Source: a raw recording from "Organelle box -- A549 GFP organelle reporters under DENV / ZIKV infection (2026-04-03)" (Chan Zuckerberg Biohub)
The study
Live A549 human lung adenocarcinoma cells, each well carrying one GFP-tagged organelle marker, were imaged in 3D every 6 hours on a spinning-disk confocal in two uninfected wells, a Dengue-virus well and a Zika-virus well. The collection lets organelle reporters be compared across these conditions over time.

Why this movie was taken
It is one of 9 Zika-well fields (well D6) with this marker, not chosen for what it shows. Left panel: GFP-tagged MAP1LC3B, a marker for autophagosomes, as a maximum projection that may not span the cells' whole depth, shown in grey with gamma 0.7; the brightest parts can saturate. Right panel: label-free phase of the same field, one plane. Scale 0.352 µm per pixel. Four frames, at 0, 6, 12 and 18 h after the first; filming began a few hours after virus was added, exact delay and dose not given. No channel reports which cells are infected. Cells can move, divide or detach unseen between frames. No correction for bleaching, drift or focus was made. Fields of one well may overlap and are not independent replicates.

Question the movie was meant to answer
In a well given Zika virus, do the level and distribution of the GFP-MAP1LC3B signal, and the shape and number of the cells, change over 18 h, and if so how?

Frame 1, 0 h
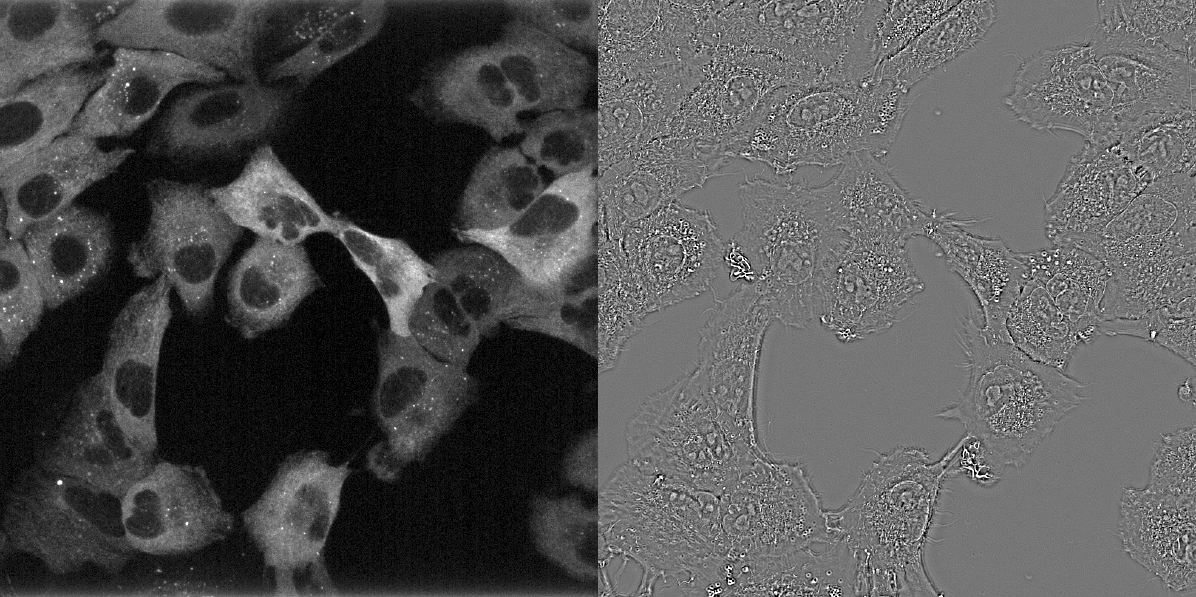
These A549 lung epithelial cells are in a resting-looking autophagic state. Most GFP-MAP1LC3B is spread through the cytoplasm, with only a few to a few dozen small puncta per cell, often near the nucleus. LC3B normally sits in the cytosol as a soluble form until it is joined to phosphatidylethanolamine on growing autophagosome membranes. The diffuse signal is therefore mostly the unlipidated pool, and the puncta are probably autophagosomes, although small aggregates can look alike. Puncta number reflects both formation and clearance by lysosomes, so a later rise could mean either more autophagy or blocked turnover.

Zika virus replicates on remodelled ER membranes. In other cells it has been reported to induce autophagy, to cleave the ER-phagy receptor FAM134B, and to cause vacuolation and death. This movie tests whether any such change appears here, without showing which cells are infected.

The cells are flat and spread, holding neighbours in loose sheets around open gaps, with fine protrusions at free edges. Two joined cells and one at the right carry much more reporter without more puncta, probably from uneven expression. Several nuclei are lobed or fragmented-looking, including in one bright cell; this early, they may reflect earlier division errors rather than virus. No widespread rounding or death is evident.

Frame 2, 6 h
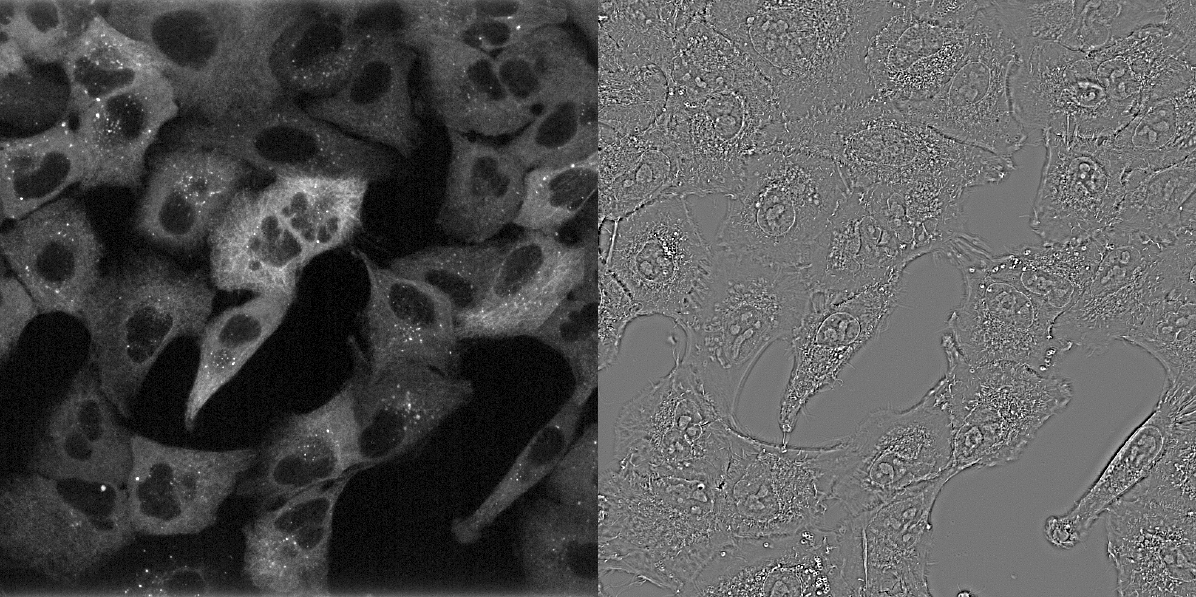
Several cells now gather GFP-MAP1LC3B puncta into brighter groups beside the nucleus, while most of the reporter stays diffuse. In some, including the tapered cell below the brightest pair, the puncta lie in or around a paler juxtanuclear patch that excludes diffuse reporter, probably a membrane-rich Golgi/centrosome region. In other cells dynein carries autophagosomes there to meet lysosomes. The change could mean more formation, slower clearance or simple regrouping, and starvation, crowding or virus could each cause it.

The two brightest cells, joined only by a narrow bridge at 0 h, have probably drawn together into one compact pair with two lobed nuclear groups side by side. The pair holds about as much total reporter as both cells did before, nearly twice what the lobed one held alone, so it need not come from a division. The tapered cell, with one smooth nucleus, is then most likely the dimmer rounded cell that lay just below them, now stretched out with its total reporter almost unchanged. The pair's cytoplasm has a fine fibrous texture, perhaps from LC3B associating with microtubules.

Cells have moved and spread, narrowing the central gap, and a spindle-shaped cell, untraced from 0 h, now crosses ground that was bare. Attachment and motility remain intact, with no widespread rounding or vacuolation.

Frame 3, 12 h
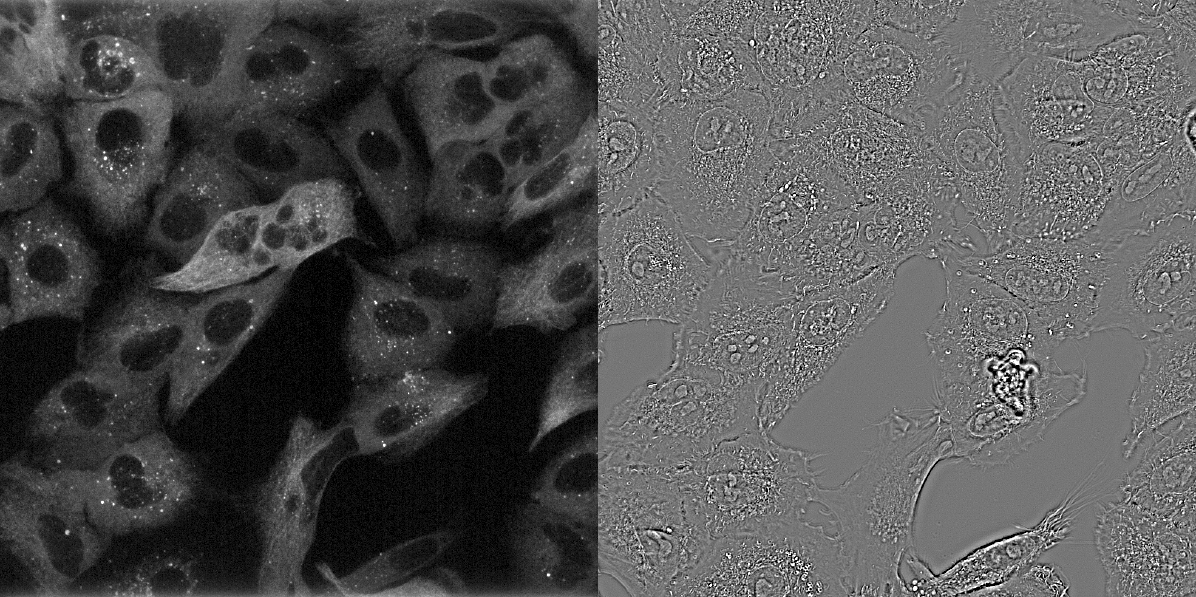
Autophagosome-like puncta persist without a field-wide increase, and most GFP-MAP1LC3B is still diffuse. Cells differ more than they change together: the bright lobed pair now has a looser group of puncta on one side, and many neighbours keep scattered ones. One small cell holds enlarged bright puncta, not around its nucleus but inside a rounded zone that the C-shaped nucleus curves around, where fainter puncta already lay in a nuclear hollow at 6 h. In A549 cells Zika replication vesicles gather on one side of the nucleus in an aggresome-like zone (PMC13288479), so this shape would fit infection, but a crowded centrosome or autolysosome cluster would look the same.

The tapered cell has broadened against its neighbour and its diffuse reporter has dimmed, mostly because its reporter is spread over a larger area, with some loss by turnover or bleaching. The bright pair has stretched into a point and lost about a quarter of its total signal at nearly the same area, so thinning alone does not explain its dimming. Its rounded dark compartments persist and were present from the start, favouring nuclear lobes or micronuclei over new virus-induced vacuoles.

A refractile, blebbed clump now lies over a cell beside the gap, probably remains of a dead cell, whose origin and cause are unseen. The cell beneath stays spread, and surrounding cells keep migrating, so death is not widespread.

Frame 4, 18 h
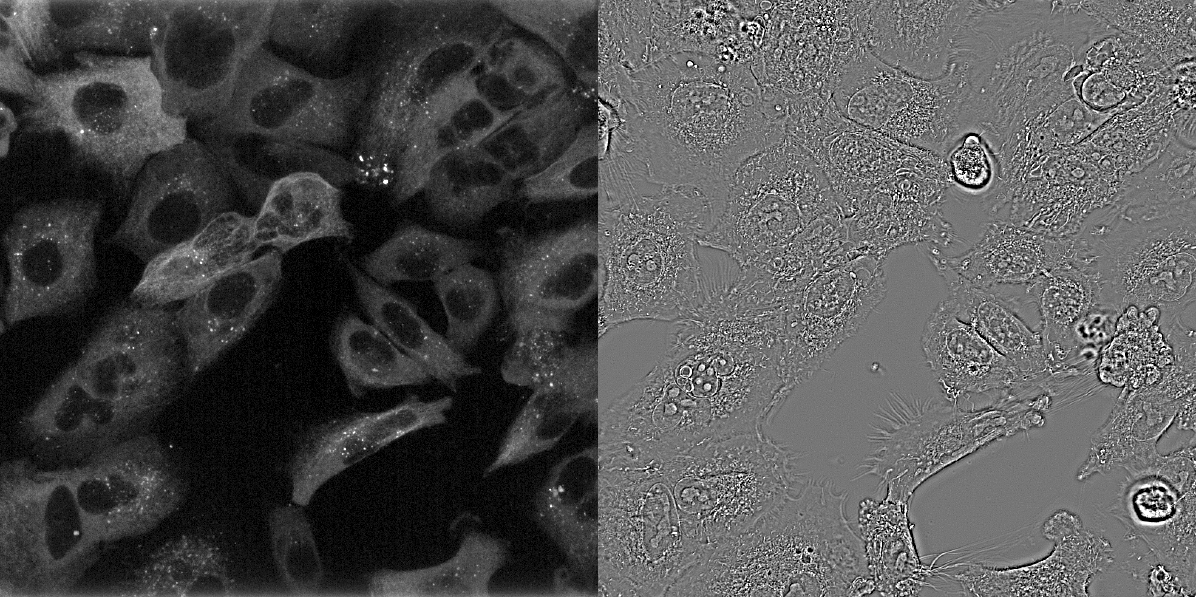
Several cells are now rounding or dying, while most still hold diffuse GFP-MAP1LC3B with scattered puncta. Where an angular cell lay spread at 12 h, a compact refractile body shows intense puncta and little diffuse signal; probably that cell died and lost its soluble reporter, though its upper part may lie outside the projection. The small cell that packed puncta into its curved nucleus at 12 h is no longer recognisable, and dark granular debris lies near its place, so it too may have died. A blebbed body full of small puncta and another refractile round one lie near the gap. The round one shows no diffuse disc of reporter, as a rounded mitotic cell would if it lay within the projection, so a dying cell is more likely. Infection, ordinary turnover and earlier damage remain possible causes.

The bright pair has dimmed further and narrowed to a waist, probably pulling apart as it migrates. Its fibres stand out more, and strands cross its lobed nuclei. In infected A549 cells a microtubule cage encloses the nucleus and viral vesicles (PMC13288479), but thinning cytoplasm could expose ordinary fibres too. In a neighbour below, a nucleus that was one oval at 12 h probably now forms several sharply outlined lobes holding separate nucleoli.

Two close pairs of smaller cells stand where two larger cells lay at 12 h, suggesting unseen divisions, so growth probably continues alongside loss. There is still no field-wide puncta increase, so this field shows no uniform autophagic response.

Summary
LC3B is held mainly as a soluble cytosolic pool, and a small part is attached to autophagosome membranes, so puncta number balances formation against lysosomal clearance. At 0 h, spread A549 cells held mostly diffuse GFP-MAP1LC3B with scattered puncta. By 6 h, several cells had grouped puncta beside the nucleus, probably where autophagosomes meet lysosomes. By 12 h, cells differed: one small cell packed bright puncta into a zone enclosed by its C-shaped nucleus, while many kept scattered ones.

The two brightest cells, joined by a bridge at 0 h, probably drew together by 6 h into a pair with two lobed nuclear groups, holding about the same total reporter. The pair stretched by 12 h, then narrowed to a waist and showed a clearer fibrous network at 18 h. Cells kept migrating and reshaping the gaps. Probable dead-cell remains appeared at 12 h. By 18 h there were a compact body with intense puncta, a blebbed body, another round one, and debris near where the C-nucleus cell had been. Close pairs of small cells suggest unseen divisions.

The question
Partly answered. Reporter level fell: typical diffuse signal per cell area dropped by about 25% from 0 to 18 h. It fell about 16% in two other Zika-well fields but 0 to 4% in three uninfected fields, so bleaching alone is an unlikely cause if all wells were exposed alike. One cell brightened between 12 and 18 h, so dimming was not uniform. Puncta per cell area showed no clear rise, so any response is in individual cells: juxtanuclear groups, a cluster in a nuclear hollow, fibres and intensely punctate dying bodies. Most cells stayed spread, with a few rounded or blebbed by 18 h. Cell cover rose to 6 h and then stopped, as in the other two Zika fields, while it kept rising to 18 h in the uninfected ones. Slower growth, more loss or different starting density could explain this; movement across the borders prevents a net count. The differences are suggestive, not proof of a Zika effect: infection is unlabelled, and only one Zika well and two uninfected wells, few fields each, were compared.

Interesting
1. Lobed or multiple nuclei recur from 0 h and are also common in the uninfected fields, so they are probably a trait of this line, from failed cytokinesis or mis-segregation. One oval nucleus probably became sharply lobed between 12 and 18 h. DNA and lamin labels with an infection marker would show whether virus adds to it.

2. The bright pair starts as two cells on a bridge, seems to share one cytoplasm at 6 to 12 h, then forms a waist. They may be sisters that never fully separated, or neighbours overlapping. The total reporter supports two cells throughout; their relationship is uncertain. Imaging every few minutes with membrane and midbody markers would distinguish these.

3. The pair's reporter looks fibrous, more so as diffuse signal falls, with strands over the nuclei. LC3B may bind microtubules, or thinning may expose cytoplasm between organelles. Uninfected cells show fibrous reporter too, so it is not specific to virus, although infected A549 cells build microtubule and vimentin cages (PMC13288479). A tubulin label, nocodazole and lipidation-deficient LC3B (G120A) would test this; G120A should keep fibres if binding does not need lipidation.

